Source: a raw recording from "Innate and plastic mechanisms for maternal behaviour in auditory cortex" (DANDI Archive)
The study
Mouse pups away from the nest emit ultrasonic distress calls, and virgin females can come to retrieve them while co-housed with a mother and litter. The authors imaged calcium in excitatory or inhibitory auditory cortex neurons of female mice while playing pure tones, recorded pup calls and tempo-morphed calls. 'Prototypical' calls have the most common interval between syllables.

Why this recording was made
It is one of many, not chosen for what it shows, and may be uneventful. Mouse NV50 (C57BL/6), a co-housed virgin tested for retrieval every 12 hours, was imaged while naive, at first retrieval (this file) and 24 h later. Prototypical and non-prototypical calls were played; the session name lists j1a and j3a (non-prototypical) and j8a (prototypical), but sound times are not stored. Single grey panel: in vivo two-photon imaging of a calcium indicator (not named) in excitatory neurons; brighter means more calcium, which rises with firing. Raw frames 492-725 of 1220, 3.9 frames per second, clip 0-59.14 s; running mean of 3 frames (0.8 s), slight smoothing, fixed contrast, gamma 0.7. No motion or bleaching correction; scale and orientation unknown. The averaging blurs fast changes.

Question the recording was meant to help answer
Which neurons, if any, change calcium when different pup calls are played, and how does this compare across stages of co-housing?

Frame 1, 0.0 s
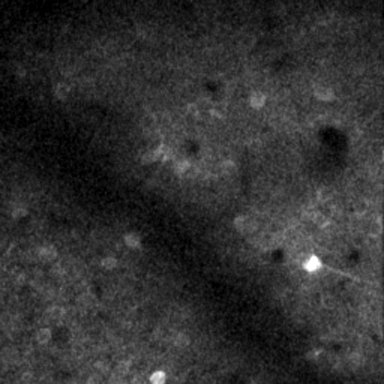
Excitatory neurons of the auditory cortex lie here in a mesh of their own and their neighbours' dendrites and axons, the neuropil, which gives the diffuse glow between cell bodies. When such a neuron fires, voltage-gated channels let calcium in, and the indicator brightens within a fraction of a second, then fades over roughly a second or more as pumps clear the calcium. In other work, sound-evoked firing in superficial auditory cortex is sparse, so a pup call may recruit only a few of these cells. The experiment asks which ones, whether syllable timing matters, and whether that changes as this virgin begins to retrieve pups.

At this moment most visible neurons are dim, some as faint rings because the indicator is largely kept out of the nucleus, which fits low resting calcium. Two somata stand out, one with a thin process, probably a dendrite, running from it. A single frame cannot tell whether they are firing, express more indicator or are calcium-loaded and unhealthy; only a rise and fall would show activity. The broad dark band is probably the shadow of an overlying blood vessel, and the dark round gaps are vessels in cross-section or unlabelled cells, so neurons there go unsampled.

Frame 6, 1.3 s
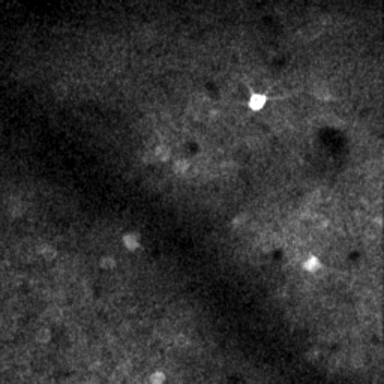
A previously quiet neuron has just fired, most likely a burst of action potentials. Its soma was faint until about 0.5 s, became a ring by 0.8 s, then flared by 1.0 s and was brighter still at 1.3 s, with several thin dendrites now visible. Spikes travelling back into dendrites probably open calcium channels there too. The nucleus stayed dimmer at 1.0 s, so this looks like calcium rising in the cytoplasm of an intact cell. Its neighbours did not flare with it, which argues against a shared focus shift and fits sparse firing.

The neuron that began bright is now decaying: its dendrite has almost vanished while its soma remains bright. Thin processes generally clear calcium faster, having more membrane per volume, so it had probably fired before the clip. The other bright soma also dimmed. A cell beside the vessel shadow fired slightly earlier: it rose from the first frames, peaked near 0.8 s and was already fading by 1.3 s. Without sound times, these events could be call-evoked or spontaneous.

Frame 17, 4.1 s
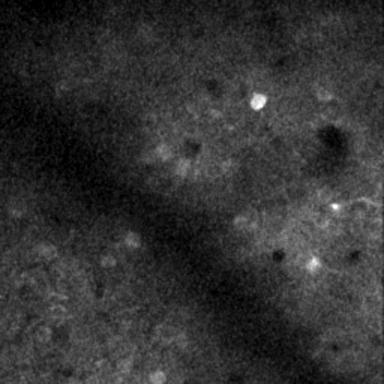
Firing has passed from one neuron to others, each active alone or nearly so. A soma beside the large round gap, invisible at 1.3 s, appeared by 1.8 s as a ring and sank back into the neuropil by about 3.1-3.6 s. This weak, brief rise probably reflects far fewer spikes than the earlier burst.

The burst neuron is now recovering. Its dendrites faded first while the soma stayed bright, dimming clearly only by 4.1 s, which supports the idea that thin processes clear calcium faster. The cell beside the vessel shadow has also dimmed.

At 4.1 s a compact spot much smaller than a soma has flared, with a thin, curving process joined to it; only a faint speck was there at 3.6 s. This is probably a dendrite crossing the imaging plane from a neuron whose soma lies outside it, filled with calcium by back-propagating spikes or a local dendritic spike. An axon is less likely but possible.

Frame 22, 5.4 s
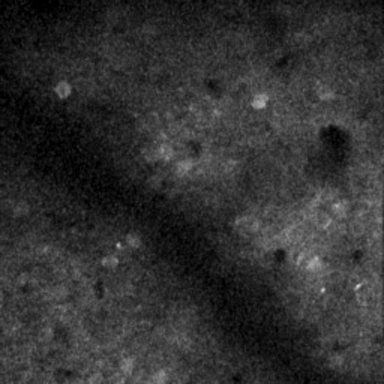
Another isolated neuron, on the near margin of the vessel shadow and far from the dendritic flare, has probably begun to fire. Its soma was a faint arc at 4.1 s, climbed from about 4.6 s and levelled near 5.1-5.4 s as a ring with a dimmer centre, so calcium is rising in cytoplasm around an intact nucleus. The rise is modest, suggesting fewer spikes than in the first burst.

The presumed dendrite is clearing its calcium: its thin process faded by 4.9 s and the compact spot had lost more than half of its rise by 5.1-5.4 s, which supports a transient. Both bright somata also dimmed, as expected if neither is still firing strongly.

New puncta, one between two dim somata from 4.4 s and two more below the bright lower soma from about 5.1 s, could be dendrites or axonal boutons of active cells. However, the tissue slid sideways by a small fraction of a soma's width and some resting rings blurred, so a small focus change may have contributed, to the puncta especially.

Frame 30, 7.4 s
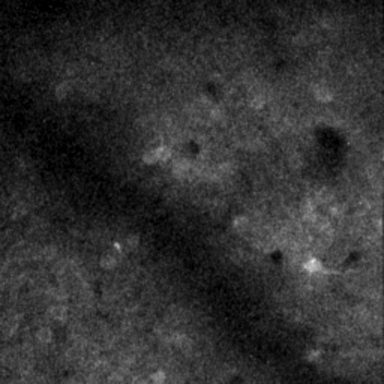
The ring-shaped neuron at the shadow's margin has completed a rise and fall, so its earlier brightening was probably a real burst. It kept climbing to a peak near 6.1-6.4 s, then faded in steps over about a second, leaving only a faint ring by 7.2-7.4 s. The tissue was moving, so lost focus may have hastened the fade, but the cell did not simply blink out. The upper bright neuron is also clearing its calcium, dimming gradually since about 2.5 s and close to the neuropil by 7.4 s.

The lower bright soma brightened again between 6.7 and 7.2 s, and a thin process, probably a dendrite, appeared beside it. A new burst that also loaded the dendrite would explain this. However, the tissue shifted in the same half second: vessel gaps moved or changed outline. The plane may instead have moved onto a brighter part of this cell and its dendrite, so firing is plausible but unproven.

The compact dendritic spot brightened a second time, less strongly, near 6 s, perhaps a few more spikes in its parent cell. The two puncta below the lower soma vanished by 6.1 s, too ambiguous to call activity.

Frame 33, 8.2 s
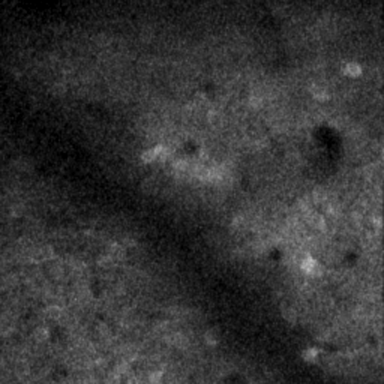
Two well-separated neurons have probably begun to fire. Above the large vessel gap, a soma indistinguishable from neuropil at 7.4 s became a faint ring by 7.7 s and brightened to 7.9-8.2 s with its centre still dimmer, as expected when calcium rises in cytoplasm around an intact nucleus. At the far end of the vessel shadow another soma, with a short process, rose from about 7.2 s to a peak near 7.9 s. The nearest visible soma to the first cell did not rise with it, so this is not a local group firing together. However, the tissue is moving and its overall glow is rising too, so both cells could have been carried into focus; a later decay with the plane steady would be the better test.

The lower bright neuron lost its dendrite by 8.2 s while its soma stayed bright, though dimmer. Faster dendritic calcium clearance would look like this, but the vessel gaps shifted and the punctum and faint rings across the shadow blurred out over the same frames. The dendrite thus came and went alongside movement, which weakens the case for a new burst near 7 s.

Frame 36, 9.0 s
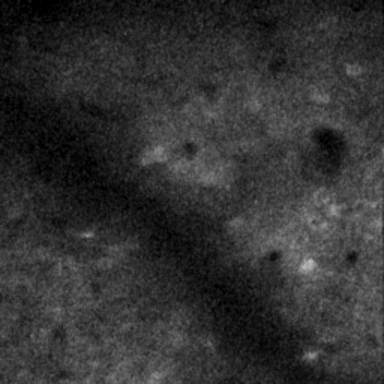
The neuron above the large vessel gap is probably clearing calcium after a brief burst. Its ring held near its peak until 8.4 s, then dimmed through 8.7 s to well below it by 9.0 s, while its dimmer neighbour changed little. This rise and fall supports firing, but it isn't the clean test I wanted, because the vessel gap changed outline by 9.0 s and a focus shift could have hastened the fade.

Across the vessel shadow, a small elongated structure brightened steadily from 8.4 to 9.0 s, with no soma visible beside it. It is too narrow for a cell body and is probably a short stretch of dendrite whose calcium is rising, although an axon or a process moving into focus would look similar.

A small bright patch and faint rings below the large gap also became clearer. With the plane moving, better focus explains them as well as activity does. The lower bright soma stays bright without its dendrite, giving no sign of a fresh burst.

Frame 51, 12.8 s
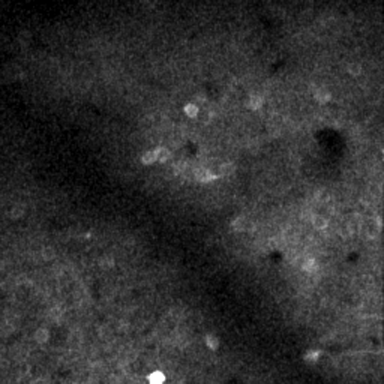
A neuron at the field edge, below the vessel shadow, has probably fired a strong burst. Its soma was barely above the neuropil through 10.8 s, then saturated the display by 11.5 s with thin dendrites lit. The upright dendrite had faded by 12.8 s while the soma stayed saturated, again fitting faster clearance in thin processes. A focus shift is unlikely to explain so large a rise.

The neuron above the large vessel gap brightened again by 9.7 s, so its dip at 9.0 s, which I read as clearance, was probably partly defocus or a pause before more spikes. It stayed bright to 11.5 s and fell to a faint ring by 12.3 s while its neighbour remained visible, a better sign of firing.

Two other somata appeared with it by 9.7 s and persisted. Shared input could recruit them together, but so could refocusing, which probably also sharpened the paired rings beside the shadow. The small process across the shadow faded after 11.5 s, supporting a transient. By 12.8 s a new elongated patch, probably dendritic, had brightened.

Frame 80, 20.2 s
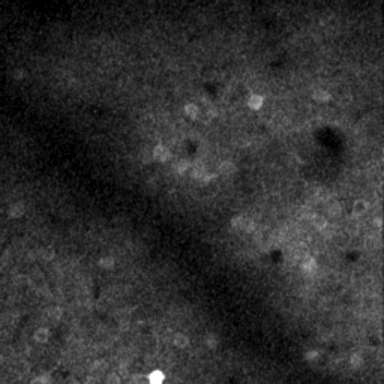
The neuron at the field edge has probably fired a second strong burst. Its soma still saturated the display at 15.4 s, fell to moderate brightness by 17.7-18.9 s, then climbed from 19.2 s and saturated again by 19.5 s, with an upright dendrite lit at 19.7 s. This fall and return fits calcium clearance followed by new spikes, and makes a permanently calcium-loaded, unhealthy cell unlikely. The first decay outlasted a typical single transient, so repeated spiking probably prolonged it.

Other structures brightened just before it. The compact dendritic spot that flared at 4.1 s flared again near 18.4-18.7 s, and two somata along the far part of the vessel shadow, both faded by 17.9 s, rose again to peak near 19 s. In the upper group one neuron dimmed to 17.4 s, recovered briefly at 18.2 s, then sank to a ring, while its neighbour, apparently the cell that burst at 1.3 s, brightened modestly. These events, spread over about a second and a half, could reflect a shared sound, spontaneous network activity or chance.

The elongated patch, probably dendritic, peaked near 16.6-16.9 s and faded by 20.2 s, so its calcium was probably replenished before clearing. Some resting rings still sharpened or blurred, so the smaller changes remain uncertain, and the repeat burst cannot be tied to a call.

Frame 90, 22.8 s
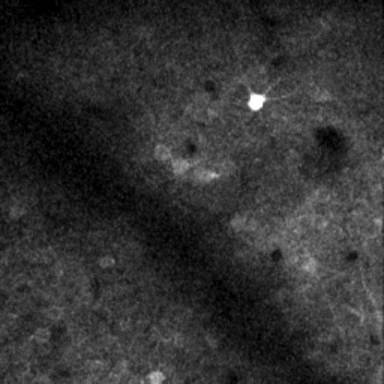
A neuron in the upper group, the same cell that burst at 1.3 s, has fired a strong burst and then probably another. It was already moderately bright at 20.2 s. By 20.7 s its soma had brightened around a dimmer centre, and by 21.0 s it saturated the display with at least three dendrites lit, the same arrangement as in its opening burst, as expected if back-propagating spikes carried calcium entry outward. The dendrites faded from 21.5 s, before the soma dipped at 22.0-22.3 s; both flared again by 22.8 s.

The burst at 21 s is secure because the surroundings changed little during its rise. The one at 22.8 s coincides with a wider change: a patch and soma beside the vessel shadow brightened and thin processes appeared at the field's edge. The tissue did not slide sideways, so broader activity is plausible, although a small depth shift could contribute.

The field-edge neuron meanwhile decayed over about two seconds, so the two strong cells were not simply bursting together. Repeated bursts could follow successive sounds or arise spontaneously.

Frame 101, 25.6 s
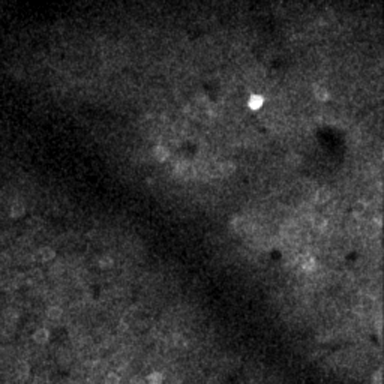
The strongly bursting neuron in the upper group has probably stopped firing hard and is clearing its calcium. Its dendrites were brightest and most extensive at 23.3 s, then faded from the thin outer stretches inward, leaving short stubs by 24.6 s and none by 25.6 s. The soma stayed saturated until about 25.1 s and has only begun to dim. This ordered decay strengthens the case that the second burst was real, although focus may have enhanced its peak.

A neuron directly beside it rose to a ring with one brighter side at 23.3 s and faded over about 1.5 s, probably a weaker response of its own. At the same moment, thin branching processes at the tissue's edge and below the large vessel gap flared, then mostly vanished by 24.1 s. Dendrites of several cells may have been driven together by shared input, perhaps a sound, but the moving plane could have grouped them. The patch beside the vessel shadow faded early, leaving its activity unresolved.

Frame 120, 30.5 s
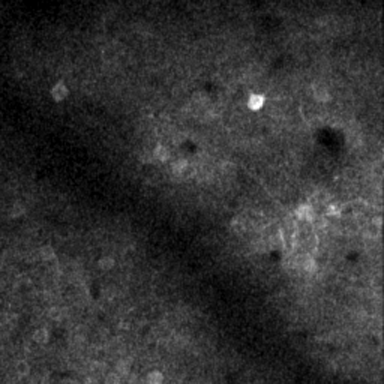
A burst in one neuron has given way to coincident activity in several separate structures. The first neuron, beside the smaller vessel gap near the shadow, flared by 26.4 s with a thick proximal dendrite. After its peak near 26.6-26.9 s, the dendrite's signal halved in about 0.5 s and the soma's in about 0.8 s; the soma sank into the neuropil by about 29.7 s. Its immediate neighbours did not flare, so a brief burst followed by calcium clearance fits well. The strongly active upper neuron also fired again, rising from 26.9 s to a peak near 27.7 s before dimming.

At 30.5 s, a soma below the large gap brightened together with a fan of three thin processes running from beneath it. Their shared onset suggests they are that neuron's own dendrites, although processes of other cells could be mixed in. The compact spot beside it rose too; because it flared earlier, at 4.1 and 18.7 s, while this soma stayed dim, it probably belongs to a different neuron. The ring-shaped cell at the shadow's margin rose from 30.0 s, and the upper neuron brightened again with a thin dendrite. So at least four separate structures became active within about half a second. Shared input is plausible, perhaps a sound or a spontaneous network event. The processes lit at 23.3 s were different ones, so this is not a repeat of that event.

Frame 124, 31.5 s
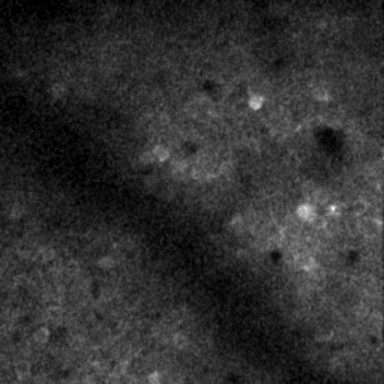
The coincident activity below the large vessel gap is ending, and thin processes are clearing calcium first. The fan of processes peaked near 30.7 s, lost half its signal in about 0.5 s and had almost gone by 31.5 s, while the soma above it was still near its peak and stands out as a rounder body. This is the order expected if the fan is that neuron's dendrites. The compact spot beside that soma brightened to about 31.0 s, then shrank as its curving process faded; it is probably a dendritic stretch or branch point of another cell. This staggered rise and fall supports a real, brief event. The upper neuron also lost its thin dendrite, then dimmed steadily, so it probably added no new spikes.

The ring-shaped soma at the shadow's margin halved within about 0.5 s of its 30.5 s peak and kept fading to 31.5 s. Its graded fall, with little sideways tissue movement, resembles its fade after the earlier event at about 6 s, so a brief burst is the likelier reading, though a depth shift cannot be ruled out. Some vessel gaps changed outline by 31.2 s, and the modest brightening of a soma beside the smaller gap is unresolved.

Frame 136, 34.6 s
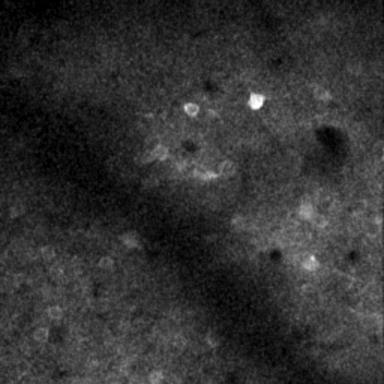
The strongly active upper neuron has fired another burst, after about a second of continued calcium clearance. Its soma was still only moderately bright at 32.5 s, but by 33.0 s it saturated the display with two thin dendrites lit. The dendrites had gone by 34.1 s and the soma was only starting to dim at 34.6 s, repeating its earlier pattern. Its neighbours barely changed during the rise, so focus cannot explain it.

A soma across the vessel shadow began brightening slightly earlier, by 32.5 s, peaked near 33.0-33.5 s and faded, probably a weaker burst. The two overlap, but their onsets differ and no sound times exist to link them. By 34.6 s a third neuron, faint at 34.1 s, had flared as a ring around a dim nucleus, probably starting to fire. Nearby resting outlines and an elongated patch sharpened too, so focus may add to its brightness.

Below the large gap, the compact dendritic spot was nearly gone by 32.5 s, while its neighbouring soma faded more slowly, consistent with the earlier event ending.

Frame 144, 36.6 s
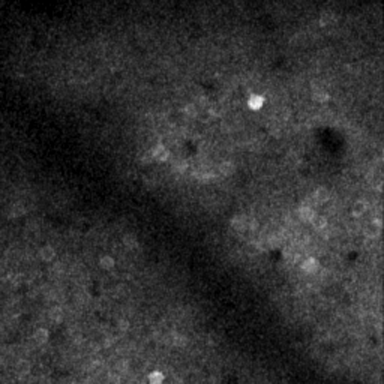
The neuron at the field edge, apparently the one that burst twice earlier, has fired a third burst. Its soma was faint at 34.8 s, brightened steeply to near display saturation by 35.3-35.6 s with short processes on either side, then lost those processes and dimmed by 36.6 s, having halved in about a second. The jump is too large for a focus change. It was weaker than the two earlier bursts, which held the whole soma at saturation, and its decay began sooner, suggesting fewer spikes.

The upper neuron, which had begun to dim, saturated again from 34.8 to 35.8 s before fading, so a few extra spikes probably delayed its recovery. The nearby ring-shaped neuron faded over about a second from 34.6 s, consistent with a brief burst.

Beside the shadow, the elongated patch peaked near 34.8-35.1 s and appeared continuous with the adjacent ring-shaped soma at 35.3 s; both faded by 36.4 s. The patch might be that cell's dendrite, but when the patch was brightest, near 17 s, this soma stayed at its resting level. Two neighbouring cells active together now, or a local dendritic signal then, would both fit. New rings elsewhere by 36.4-36.6 s probably reflect movement.

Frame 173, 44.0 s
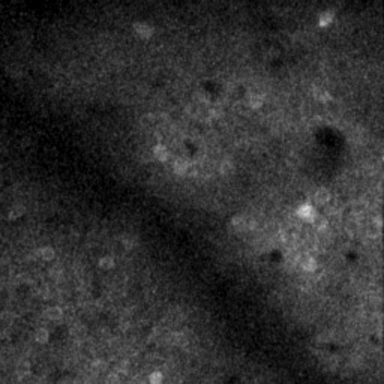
The strongly active upper neuron fired once more, then cleared its calcium almost to the level of the neuropil, its lowest since the burst at 21 s. By 37.9 s its soma saturated the display with thin dendrites lit. The dendrites had gone by 39.2 s, and the soma faded steadily until it was only a faint patch at 42.5-44.0 s. This recovery makes chronic calcium overload unlikely and suggests that repeated spikes had kept its calcium high. A neuron across the vessel shadow fired half a second after it, peaking near 38.7 s and fading by about 40 s.

As the upper neuron fell silent, other cells became active close together. The soma below the large vessel gap, last active near 31 s, rose from 41.7 s; a patchy neuron at the field's upper edge and the field-edge neuron followed by 42.2 s, both peaking near 42.8 s and fading over the next second. The first of these dipped at 43.3 s, then climbed again to 44.0 s while the ring beside it changed little, which favours firing over refocusing. Onsets within about half a second make shared input plausible, but without sound times coincidence remains possible.

Bright puncta beneath the lower soma flared at about 40-41.5 s. They were probably active dendrites, although movement could have revealed them.

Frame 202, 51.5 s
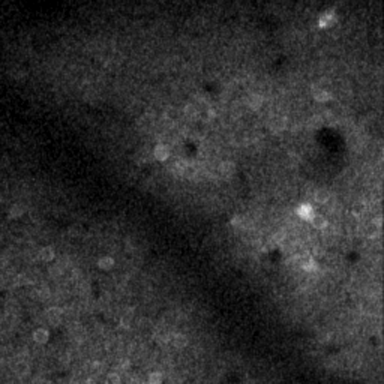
The strongly active upper neuron has fired again after its quiet spell, as one of several cells recruited within about a second. A neuron beside the shadow began first, at 44.8 s and peaking at 45.1-45.3 s. The upper neuron rose from 45.1 s, the compact spot and the soma below the large gap from 45.3-45.6 s, and the neuron across the shadow from 45.8 s, peaking at 46.6 s. Their peaks are staggered but their onsets cluster, so a shared drive spreading through a few cells is plausible, and so is coincidence. The upper neuron peaked near 46.3 s and sank into the neuropil by 51.5 s; no dendrites are clearly lit, so this burst was probably weaker than its strongest ones.

The soma below the large gap rose again to its highest level near 48.1-48.6 s, and the fan of thin processes beneath it reappeared at 47.6-48.4 s, in the same places as at 30.5 s. Processes that light repeatedly with this soma are most likely its own dendrites, filled by back-propagating spikes and cleared before the soma.

The patchy upper-edge neuron fired a separate burst at 49.4-49.9 s and had faded by 51.2 s. Resting rings still blur and sharpen, so the smaller changes remain uncertain.

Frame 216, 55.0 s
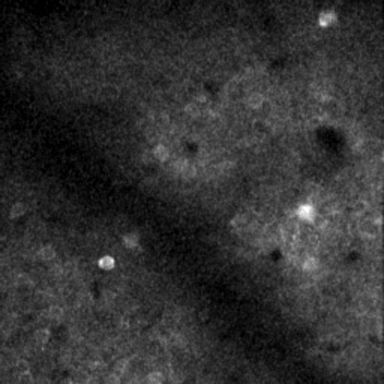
Two neighbouring neurons across the vessel shadow have probably fired in sequence. The one nearer the shadow, which also brightened near 33 s, emerged from the neuropil at 52.7-53.0 s, peaked around 53.3-53.8 s with a short process at one side, probably a proximal dendrite, and had dimmed slightly by 55.0 s. The second, which had smaller transients near 38.7 and 46.6 s, stayed a dim, steady soma until 54.0 s, then flared to a peak at 54.8 s around a slightly darker centre, so calcium is filling the cytoplasm of an apparently intact cell. Nearby resting rings did not flare, so a focus change is unlikely to explain this jump. The onsets, over a second apart, suggest separate firing times rather than one shared volley.

The patchy upper-edge neuron fired its strongest burst so far, rising from 51.5 s to a peak near 52.0 s; it faded to 53.8 s and then fired again, more weakly, at 54.5-55.0 s. The soma below the large vessel gap also rose at about 52 and 55 s from a high level. Both keep adding spikes, since single transients would have faded. The ring beside the lower soma blurred out, so some movement continues and the first neuron's weaker rise is less certain.

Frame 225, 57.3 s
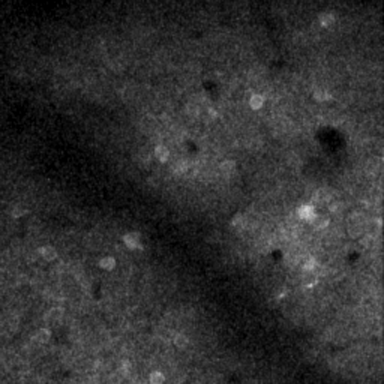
The neurons that were active at 55.0 s are now clearing calcium. The second neuron across the vessel shadow lost half its rise in about a second and settled by 56.3 s as a moderately bright soma. Having risen and fallen while its surroundings changed far less, it probably fired a brief burst. The patchy upper-edge neuron also dimmed over about a second. The soma below the large vessel gap peaked again near 55.3 s and then declined more slowly, so its renewed spiking has probably stopped or slowed. A faint ring just above the upper neuron, the cell seen beside it at 23.3 s, brightened briefly at 55.0-55.6 s.

By 57.3 s, the strongly active upper neuron itself has begun another, weak transient. Its soma, a faint ring until 56.8 s, brightened around a dimmer centre, as expected for cytoplasmic calcium. The first neuron of the pair across the shadow recovered too, and the two small streaks beneath the lower soma, probably dendrites, lit again in the same places as near 40.5 s. Recurrence at a fixed site supports real activity there. Shared input could link these events, but several resting rings and vessel edges sharpened too, so refocusing may explain part of this, especially the modest recovery.

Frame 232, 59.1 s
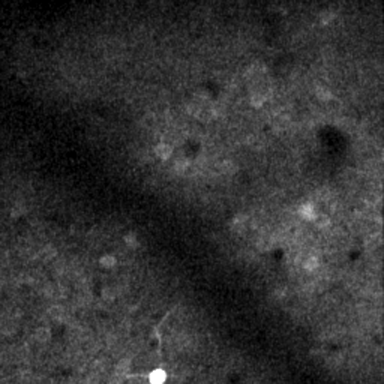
The neuron at the field edge has fired another strong burst, at least its fourth clear one: it burst strongly near 11.5 and 19.5 s and less strongly near 35.6 s, with a smaller transient at 42.8 s. Its soma was only moderately bright through 57.9 s and slightly brighter at 58.4 s. It reached display saturation over 58.6-58.9 s, as an upright dendrite that bends or branches farther out and a thin sideways process lit up. Back-propagating spikes probably carried calcium entry into these branches. Nearby resting cells stayed dim, so refocusing cannot explain the jump. The clip ends before any decay, but this cell recovered after its earlier bursts.

The upper neuron's transient peaked weakly at 57.6-57.9 s, then dropped by 58.4 s, with few spikes compared with its saturating bursts. The streaks beneath the lower soma faded over the next second and several resting rings blurred, so brief firing is plausible but lost focus probably hastened these declines. Irregular repeat bursts in one neuron could be sound-evoked or spontaneous; without sound times, selectivity for calls cannot be judged.

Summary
Excitatory auditory cortex neurons admit calcium when they spike, so their indicator brightens, then dims as pumps clear the calcium. Over this minute, activity was sparse, and most visible cells stayed near rest. Three neurons dominated. An upper neuron opened with a strong burst at 1.3 s, fell to rest by about 8 s, burst again near 21.0 and 22.8 s, reactivated near 27.7 and 30.5 s, and burst near 33.0, 35 and 37.9 s; weaker transients followed near 46.3 and 57.7 s. The field-edge neuron, bright at 0 s and dim by 8.2 s, burst strongly near 11.5, 19.5 and 58.9 s and less strongly near 35.6 and 42.8 s. A soma below the large vessel gap, quiet until 30 s, fired near 31 s and repeatedly from 42 to 55 s, and a fan of thin processes lit with it. Dendrites dimmed before somata. Other cells showed transients, for example at 26.6 and 54.8 s, several of them repeated. Onsets in separate cells sometimes clustered, near 30.5, 42 and 45-46 s. Tissue movement, worst at about 5-11 s, left many smaller changes uncertain.

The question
The movie answers this only partly. It shows which neurons changed calcium: most securely the upper cell (saturated at 1.3 s, dim at 8.2 s, saturated at 25.6 s, nearly neuropil at 59.1 s), the field-edge cell (dim at 8.2 s, saturated at 12.8 and 59.1 s) and the soma below the large gap (at rest to 30 s, bright at 48 s). Several others probably fired briefly. It cannot show that any call caused these changes, or distinguish prototypical from non-prototypical responses, because sound times are missing. Irregular bursts could be evoked or spontaneous. The tissue's diffuse glow varied by a few percent with a rough 3.8 s spacing, clearer on one side of the vessel shadow; repeated sounds, a spontaneous rhythm or subtle movement could cause it, and clips of two other recordings of this mouse lacked it. This is one session, at first retrieval, so it says nothing about change across co-housing. That needs sound-aligned, motion-corrected traces from the same cells in all three sessions.

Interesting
1. Dendrites lost calcium before their somata. In a burst that never saturated the display, near 26.6 s, the dendrite's signal halved in about 0.5 s and the soma's in about 0.8 s; near 30.7 s the fan of processes halved in about 0.5 s while the soma below the large gap stayed bright for seconds. Thin processes have more membrane per volume, so faster clearance is likely. I am fairly confident of the order, less of the cause, since extra somatic spikes or slower somatic buffering would look similar. Faster imaging, and slowed calcium extrusion in slices, would test it.

2. A few neurons burst repeatedly while most neighbours stayed quiet. In mice trained to associate a sound with water, about 5% of superficial auditory cortex neurons fire reliable bursts to that sound (PMC7459331), so a sparse bursting group could carry a learned call, but unusual excitability or strong unrelated input fits equally well here. The upper cell's recovery by 8 s and again by 44.0 s argues against calcium overload. I am confident of the repetition, unsure of the reason. Imaging them in silence and during sound, then targeted recording, would separate intrinsic from evoked bursting.

3. The fan of processes below the large gap lit at 30.5 s and again, in the same places, near 45.8 and 47.6-48.4 s, each time as the soma above it rose. It is probably that neuron's own dendrites rather than several cells sharing input. The processes that lit at 23.3 s were different ones. A compact spot beside the soma also flared without it, at 4.1 and 18.7 s, so it probably belongs to another cell. Confidence is moderate because the connections to the soma are not resolved. A volume stack or a sparse structural label would settle it.

